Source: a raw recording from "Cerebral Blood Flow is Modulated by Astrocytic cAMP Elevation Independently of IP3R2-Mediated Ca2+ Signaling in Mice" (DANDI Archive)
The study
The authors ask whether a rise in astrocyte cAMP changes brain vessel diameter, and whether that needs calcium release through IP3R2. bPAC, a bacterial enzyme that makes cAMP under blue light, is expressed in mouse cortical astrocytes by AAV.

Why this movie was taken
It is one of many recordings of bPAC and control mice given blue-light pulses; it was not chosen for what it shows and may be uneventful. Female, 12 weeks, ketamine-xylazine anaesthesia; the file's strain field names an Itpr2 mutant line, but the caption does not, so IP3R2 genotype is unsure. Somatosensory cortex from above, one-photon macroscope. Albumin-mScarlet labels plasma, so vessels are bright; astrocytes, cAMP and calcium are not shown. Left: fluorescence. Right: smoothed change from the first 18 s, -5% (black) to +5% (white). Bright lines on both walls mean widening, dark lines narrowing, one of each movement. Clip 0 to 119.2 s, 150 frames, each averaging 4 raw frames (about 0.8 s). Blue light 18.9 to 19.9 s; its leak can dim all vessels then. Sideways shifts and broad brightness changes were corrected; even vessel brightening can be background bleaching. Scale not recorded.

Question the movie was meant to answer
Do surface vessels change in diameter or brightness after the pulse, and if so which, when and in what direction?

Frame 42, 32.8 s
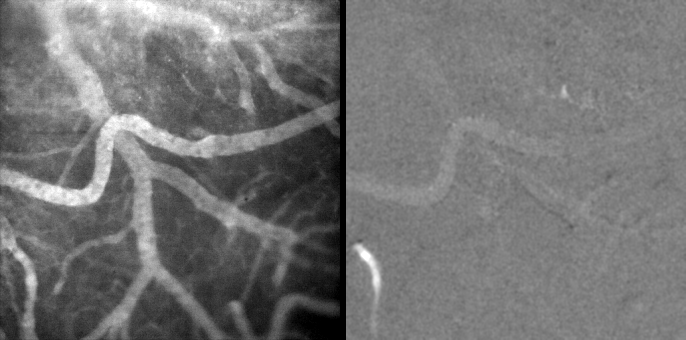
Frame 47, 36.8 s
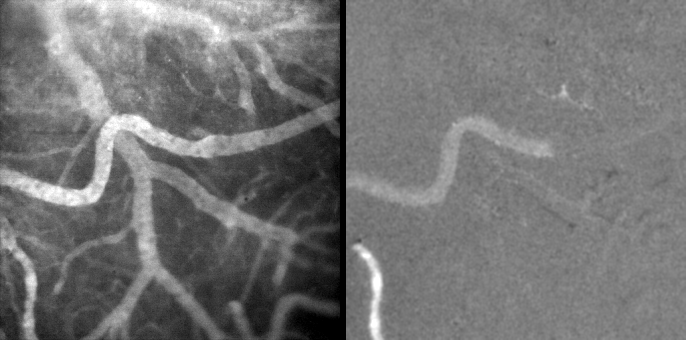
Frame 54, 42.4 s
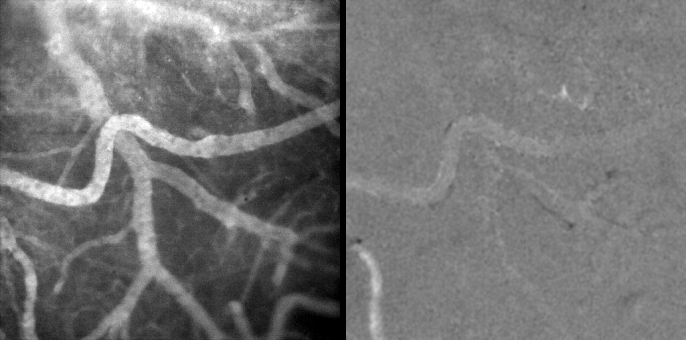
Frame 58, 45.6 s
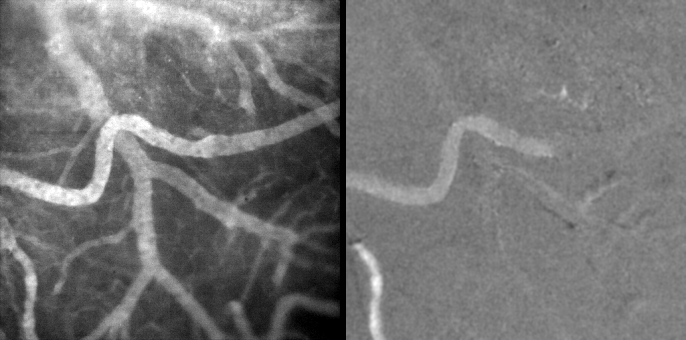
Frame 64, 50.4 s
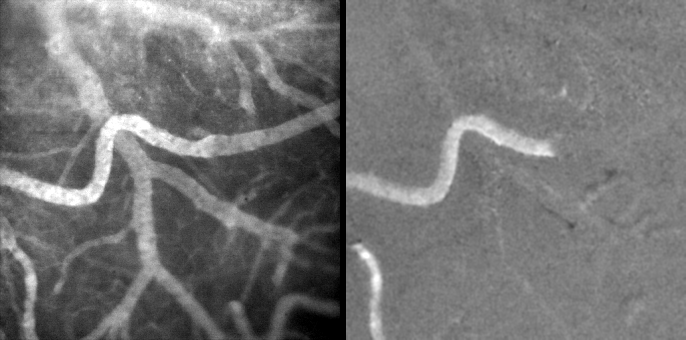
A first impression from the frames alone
A dark spot forms at the small vessel's entrance just before its plasma signal jumps, then stays. Frames: after a weak brightening (23 to 27 s) has begun to fade, a small bright and dark pair appears at the upper end at 30.4 s. The lumen below jumps by more than 3% at 32.8 s, upper end first, and fades to about a tenth of its peak by the end. The dark spot persists throughout. Established: a cell lodged in a narrow vessel excludes dye and can hold back red cells while plasma leaks past. Inference: a leukocyte, red-cell plug or focal contraction at the entrance may have filtered red cells out of this branch. The notes mention the spot but do not treat it as the possible cause. The fade while the spot remains would need partial bypass or refilling from elsewhere. A second recording of this mouse shows a similar jump about 14 s after its pulse, which argues against a chance plug and for a recurring narrowing at a fixed site.

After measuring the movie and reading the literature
A shifting plasma pocket, probably not a plug
About 13-14 seconds after a light pulse, in both recordings of one small mouse brain-surface vessel, a bright pocket of plasma at its entrance shifted inward and a plasma-rich front ran down the vessel; the 'dark spot' is where the pocket had been, and whether the flow also turned round is suggested in one recording only.

Missing first: the flow direction in the branch was never measured by line scan or at the raw 5 Hz rate, no vessel of known direction was available to validate the lag test, and nothing here tests whether light or cAMP was the trigger.

A small surface vessel leaves a hub of branches through a narrow neck. In both recordings of this vessel, from one mouse, its lumen brightens by 4-5% some 13-14 s after the pulse, in a front leaving the hub. The first reader saw this and the bright and dark pair at the entrance correctly. The proposed plug is not supported. The 'dark' place was the brightest patch on the hub axis beforehand (raw 2860), and at its lowest (2781) still exceeds the hub just upstream (2680). The patch slides 4-5 px (188) and about 4 px (189) toward the neck as the branch fills, while the hub moves at most 0.12 px. In 189, lasting darkening follows the front; in 188 a weak dark half precedes it by up to three frames, which favours the first reader on timing alone.

What moved the pocket? A changed split of plasma and cells at the hub is the safe answer. Reversal of flow in the branch is the leading version, in 1 of 2 recordings. In 188 brightness patterns move toward the hub before the front and away afterwards (-0.47 and +0.54), and single waves agree. Against it: 189 shows no reversal, with pre-front windows of the same sign as later ones; 188 windows spanning the pulse are near zero; and the test flipped sign in 1 of 3 comparison vessels. I put reversal at about 0.45 and skimming without reversal at 0.40. Contraction of the neck stays open at 0.10, because in 188 the neck's apparent width falls before and after the front (up to -5.3%), though not comparably in 189.

Could processing produce this? The right panel is smoothed, which could blur the pair, but jump and pocket were measured in the left panel. Removing broad brightness changes cannot make a front confined to one lumen. Averaging over 0.8 s could hide or alias fast flow and so affects the direction test most. The clip holds one pulse and only 18.9 s of prior baseline, so spontaneous events are undersampled.

The other two bPAC mice and two controls lack this event, but both controls show brightness steps in single vessels. Blue light alone can dilate arterioles under this anaesthetic (PMC5290324). The nearest paper opened, PMC9232412, already describes low, bidirectional flow in pial anastomoses. What may be new is only the repeated pocket shift in this one vessel. The source article was not found.

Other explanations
1) Plasma skimming without reversal: fits the front, latency, fade and 189; does not predict hub-ward patterns in 188. About 0.40. 2) Focal neck contraction altering cell entry: 188's apparent narrowing starts before the front and lasts to about f90; but a plasma core on the axis can mimic narrowing, and the 189 neck ends wider. About 0.10. 3) Leukocyte or red-cell plug: weak early dark half in 188 is for it; the spot having been a bright patch that stays brighter than the upstream hub, lasting darkening after the front in 189, and the same site twice are against. It is not formally excluded, since a small cell out of focus could dim a bright patch only partly. About 0.03. 4) Motion, focus or display artefact: hub shift <=0.12 px, jump present in the left panel and confined to one vessel. About 0.02. Trigger rivals, all open: astrocyte cAMP, direct light dilation under ketamine-xylazine, spontaneous fluctuation (two similar latencies in one vessel are too few).

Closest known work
Nearest opened: PMC9232412 (passages), a review stating that normal flow in leptomeningeal anastomoses is low, intermittent and bidirectional. Same: reversals are expected there without any occlusion. Different: no light, astrocyte or plasma-pocket observation; and this vessel is not shown to be an anastomosis. PMC7067739 (passages): pial arteriole flow reverses after MCA occlusion in rats; cause differs. PMC7571285 (passages): in vitro, local dilation lowers hematocrit elsewhere by up to 29%; same redistribution principle. PMC5290324 (passages): blue light alone dilates surface arterioles under ketamine-xylazine. PMC10487464 (passages): similar albumin-mScarlet macroscopy, diameter. Not opened: PMC8395146 (leukocyte plugging after haemorrhage), PMC13351919 and PMC11480766 (cell lingering at bifurcations). Left as possibly new: a standing plasma pocket swept into a branch at the same latency in two recordings of one vessel.

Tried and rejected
Rejected: dye-excluding object; sideways shift. Unresolved: neck contraction; direction in 189. Not specific to bPAC mice as a class of event: steps also in controls 166 (f47-49) and 183 (f84-91). Corrected from my first draft: I called the curved vessel's lag signs inconsistent, but -0.11 and -0.39 agree; only the 189 right vessel flipped. I also understated the 188 neck narrowing. Could not be run: 5 Hz raw frames, a vessel of independently known flow direction as a control for the lag test, sham pulses. One motion step failed on a software argument and was rerun; the last literature search was refused.

